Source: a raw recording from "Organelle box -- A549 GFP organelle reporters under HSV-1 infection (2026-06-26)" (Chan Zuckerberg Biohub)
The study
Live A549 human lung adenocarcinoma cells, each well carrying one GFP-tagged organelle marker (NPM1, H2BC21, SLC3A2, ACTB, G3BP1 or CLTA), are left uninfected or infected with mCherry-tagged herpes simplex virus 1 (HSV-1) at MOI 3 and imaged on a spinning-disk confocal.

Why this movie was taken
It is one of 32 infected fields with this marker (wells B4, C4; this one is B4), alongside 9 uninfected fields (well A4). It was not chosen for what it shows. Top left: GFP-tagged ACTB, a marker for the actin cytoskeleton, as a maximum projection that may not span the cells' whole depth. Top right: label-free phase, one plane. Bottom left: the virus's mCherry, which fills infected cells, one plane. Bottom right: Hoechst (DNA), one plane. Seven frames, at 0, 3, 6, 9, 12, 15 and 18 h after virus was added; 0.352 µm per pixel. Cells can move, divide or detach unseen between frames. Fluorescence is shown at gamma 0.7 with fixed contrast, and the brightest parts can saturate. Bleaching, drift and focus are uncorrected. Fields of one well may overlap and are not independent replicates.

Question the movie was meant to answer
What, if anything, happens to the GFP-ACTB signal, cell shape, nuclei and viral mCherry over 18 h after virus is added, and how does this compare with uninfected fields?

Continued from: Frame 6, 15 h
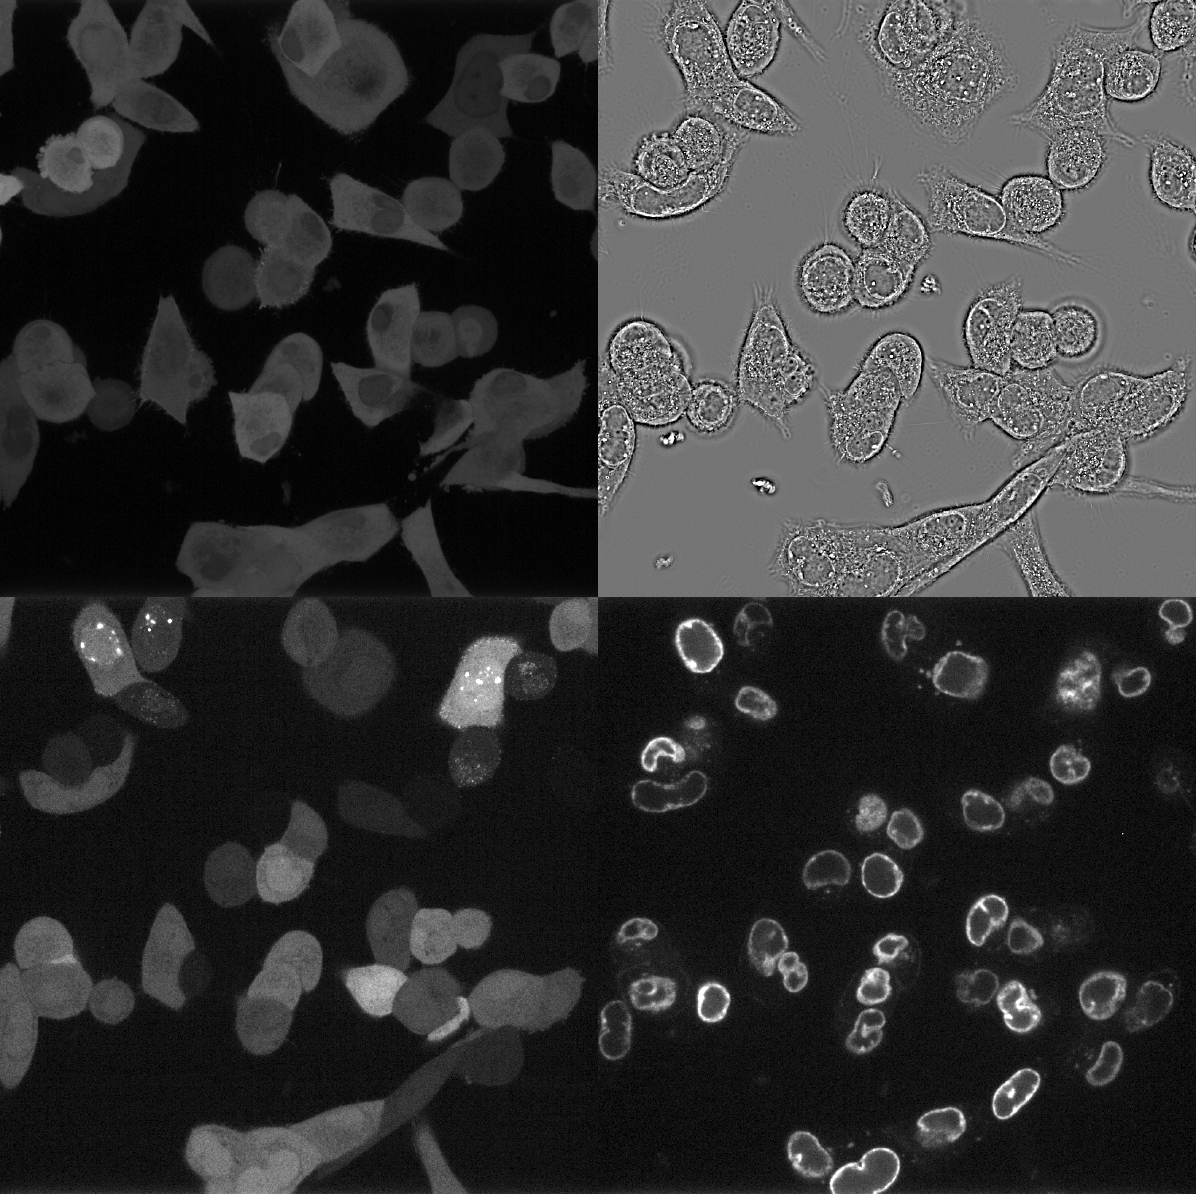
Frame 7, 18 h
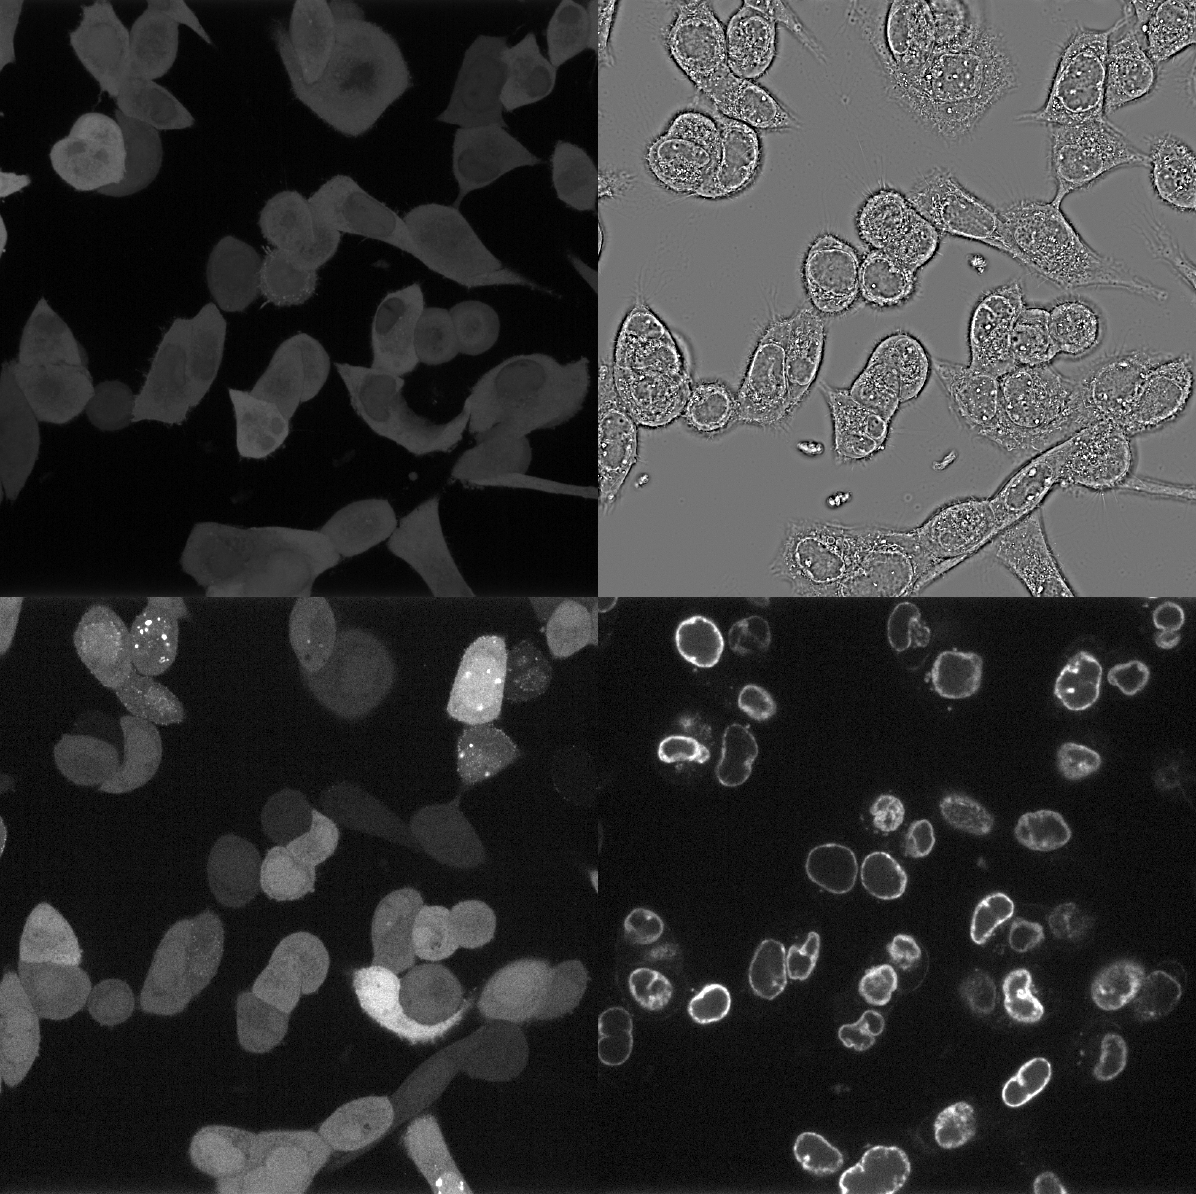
By 18 h infection has matured without evident mass lysis or detachment, and many cells still adhere and remodel. About 40 nuclei are present, as at 0 h, whereas uninfected fields gain nuclei; the infected population apparently neither empties nor expands, consistent with the cell-cycle arrest known in HSV-1 infection [PMC10374626]. Two round cells on the right have respread, one into a spindle and one into an angular cell with a thin tail. The two upper-left cells have lost their spikes and share one smooth GFP-ACTB outline, but their unequal mCherry suggests close packing rather than fusion.

The brightest upper-right cell's nucleus is again sharply resolved, as a rim with a few clumps, and its outline has grown from about 210 to 300 µm² since 0 h, as expanding viral compartments could produce. The isolated strip again joins its bright cell, making an out-of-plane arm more likely than severing.

mCherry newly appears in the central cluster's formerly negative round cell. Puncta now appear in still more cells not touching the earlier punctate pairs, weakening the neighbour-uptake case. GFP-ACTB stays mostly diffuse. Uninfected fields remain flat and nearly confluent, which ties the rounding to the infected wells.

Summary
HSV-1 turns the host nucleus into a viral genome factory while the infected cell relies on its actin cortex and adhesions to hold its shape. At 0 h these A549 cells were mostly spread, with textured nuclei and no detectable mCherry. By 3 h some had narrowed or rounded, and two showed barely detectable reporter. The strongest retraction came between 3 and 6 h. Viral expression rose out of step between cells: roughly ten were positive at 6 h, 25 at 9 h, 33 at 12 h and 40 at 15 h. From 6 h, chromatin split into strands or thinned to a rim around Hoechst-poor centres, probably because merging replication compartments, known from other HSV-1 work [PMC6832731], displaced it. By 15–18 h most in-focus nuclei had rims or compartments. Several cells respread between 9 and 18 h, though the field stayed far more open than at 0 h. GFP-ACTB stayed mainly diffuse, which fits changing cortical tension and adhesion without obvious bulk actin relocation. Mass lysis was not evident; nuclei numbered about 40 throughout.

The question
MCherry rises clearly from background at 0 h to most cells by 12–18 h. Three uninfected fields (one well) stay at background, with almost no puncta. Chromatin becomes marginalised in infected cells; uninfected nuclei stay filled and textured. The GFP footprint here falls from 59% of the field to 42% at 6 h and 37% at 9 h, then reaches 40% at 18 h, whereas uninfected fields spread from about 50% to nearly 90% and gain nuclei. Two other infected fields, one from each infected well, repeat the retraction, mCherry rise and nuclear rims. Retraction therefore belongs to the infected wells rather than to imaging, although it largely precedes detectable mCherry and an inoculum effect is not excluded. Median GFP-ACTB within cells falls by about 20%, and by 27–31% in the other infected fields, against 4–20% in uninfected ones; bleaching and viral suppression of host expression cannot be cleanly separated. The nucleus-to-cytoplasm GFP ratio rises from about 0.6 to 0.9 by 6 h and stays near 0.6 in uninfected fields. Rounded cells projected over their nuclei probably explain much of this, since some flat infected cells keep dark nuclei; actin entry is neither shown nor excluded. Fine or basal filaments may be missed.

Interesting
1. Nuclear change can precede visible reporter. The large upper cell was partly hollow at 6 h, and the spiky upper-left pair had compartmented nuclei at 12 h, all before clear mCherry. Reporter timing, genome dose or detection limits could differ. The opposite case, blotchy chromatin in the bright upper-right cell at 12–15 h, is probably an optical-plane effect, because its nucleus was compartmented at 6 h. Frequent imaging of tagged ICP8 with mCherry, in depth, would test this.

2. Infected cells respread late, as on the right between 15 and 18 h. They may rebuild adhesions after an early contraction that uninfected cells do not show. I am confident of the shape changes but unsure whether viral gene expression, entry or the inoculum triggers the contraction. UV-inactivated virus, a mock inoculum, paxillin imaging and ROCK inhibition would help separate these.

3. mCherry puncta start at 6 h within one nucleus and appear in many infected cells by 18 h, sometimes with little diffuse signal. Many lie within the Hoechst outline. Their near-absence in uninfected fields makes ordinary autofluorescence unlikely, and they arise in cells not touching earlier punctate ones. Nuclear accumulations, vesicle-trapped reporter or uptake remain possible. Lysosome and replication-compartment markers imaged in depth, plus an untagged virus, would discriminate.

